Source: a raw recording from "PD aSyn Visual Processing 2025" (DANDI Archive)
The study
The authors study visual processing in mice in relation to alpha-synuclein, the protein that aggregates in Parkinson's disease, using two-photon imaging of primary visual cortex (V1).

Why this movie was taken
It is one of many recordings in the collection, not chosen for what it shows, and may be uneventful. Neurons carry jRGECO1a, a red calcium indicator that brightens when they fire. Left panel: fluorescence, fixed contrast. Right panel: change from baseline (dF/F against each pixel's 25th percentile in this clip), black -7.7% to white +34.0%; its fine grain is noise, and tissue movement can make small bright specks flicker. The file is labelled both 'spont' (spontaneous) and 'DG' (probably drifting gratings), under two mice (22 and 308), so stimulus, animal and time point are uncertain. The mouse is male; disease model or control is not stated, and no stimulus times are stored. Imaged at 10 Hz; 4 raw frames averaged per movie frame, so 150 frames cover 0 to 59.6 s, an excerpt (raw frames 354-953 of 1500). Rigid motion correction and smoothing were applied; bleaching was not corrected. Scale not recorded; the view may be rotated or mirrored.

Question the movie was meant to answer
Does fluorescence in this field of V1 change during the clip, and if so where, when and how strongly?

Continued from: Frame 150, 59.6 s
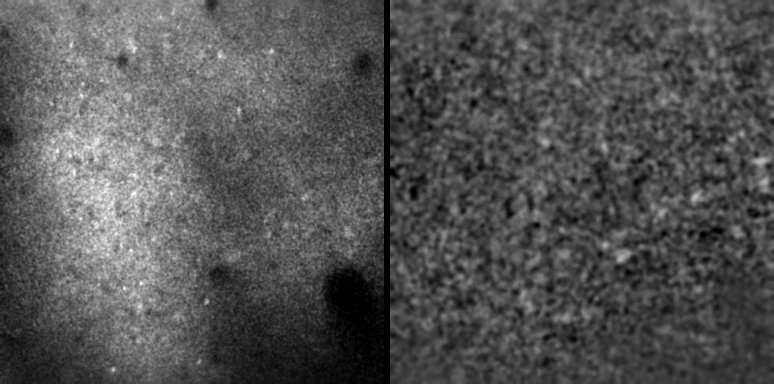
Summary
In this patch of mouse V1, neurons sit in a felt of axons, dendrites and synapses. Firing admits calcium, which jRGECO1a reports as brief brightening of somata or processes; the diffuse signal pools many fine processes. Over the minute, small, changing sets of neurons fired on top of tissue-wide swings. Grouped events appeared at 3.2, 6.0, 12.4-12.8, 14.4, 24.0-24.8, 26.0, 31.2, 34.0-34.4, 36.4, 39.2-40.0, 44.4, 49.6, 52.0, 54.4, 56.4-57.2 and 58.0 s, with quiet phases such as 12.0, 22.8, 27.2, 47.6, 50.0 and 55.6 s between them. Most cells dimmed within about a second, as expected after short bursts. Shared synaptic input, from vision or cortical state, probably drove the swings. Persistent puncta did not follow the neuropil overall, so neither focus nor illumination explains most of them; puncta did weaken at 25.2, 38.0, 38.8-39.6, 57.6-58.0 and 59.6 s, where movement is a real rival. Fluorescence also drifted down by about 3-4% over the clip, which may be bleaching.

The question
Yes, fluorescence changes. Neuropil moves between about 6% below and 11% above baseline across the whole field, often within one 0.4 s step. Compact sites, probably neurons, rise by about 30-65%, beyond the display limit. They occur in the upper field, mid-field, bright band, lower field and around the large vessel. The number of active sites rises with the neuropil, although single cells depart from it. Courses over several frames at fixed positions best support firing: a mid-field soma reaches about 40, 65 and 28% at 25.6-26.4 s, and one by the large vessel 20, 44, 27 and 12% at 30.8-32.0 s. Synchrony finer than 0.4 s cannot be resolved, and any alpha-synuclein effect cannot be judged.

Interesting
1. A four-second rhythm may be present. In two other recordings labelled as gratings, neuropil rises every 4.0 s, and that cycle accounts for about 55% of its variation; here it accounts for about 16%, but patterns of active sites still resemble one another most at multiples of 4.0 s, more than in shuffled time. Gratings could therefore have been shown here, driving these cells weakly. Confidence is moderate: the persistent puncta carry a weaker form of the same rhythm, so movement locked to the cycle could contribute. Stimulus times would settle it.

2. Some ensembles recur. About eight positions are lit together at both 24.8 and 56.8 s, where chance predicts two or three, although most other pairs of events share few. The two are 32.0 s apart, eight such cycles, so a repeated grating direction is one explanation; ensembles are also known in spontaneous V1 activity [PMC8376248]. Confidence is moderate for the recurrence, low for its cause. Tracking segmented cells through gratings and darkness would test it.

3. Cells and neuropil sometimes separate: neuropil rises with few active cells at 21.6 s, while single cells fire as it falls at 22.8, 26.4 and 45.2 s, partly because calcium lingers after bursts. This could mean subthreshold input and locally driven spiking. Confidence is low to moderate. Axon-targeted and soma-targeted indicators, with faster imaging, could test it.

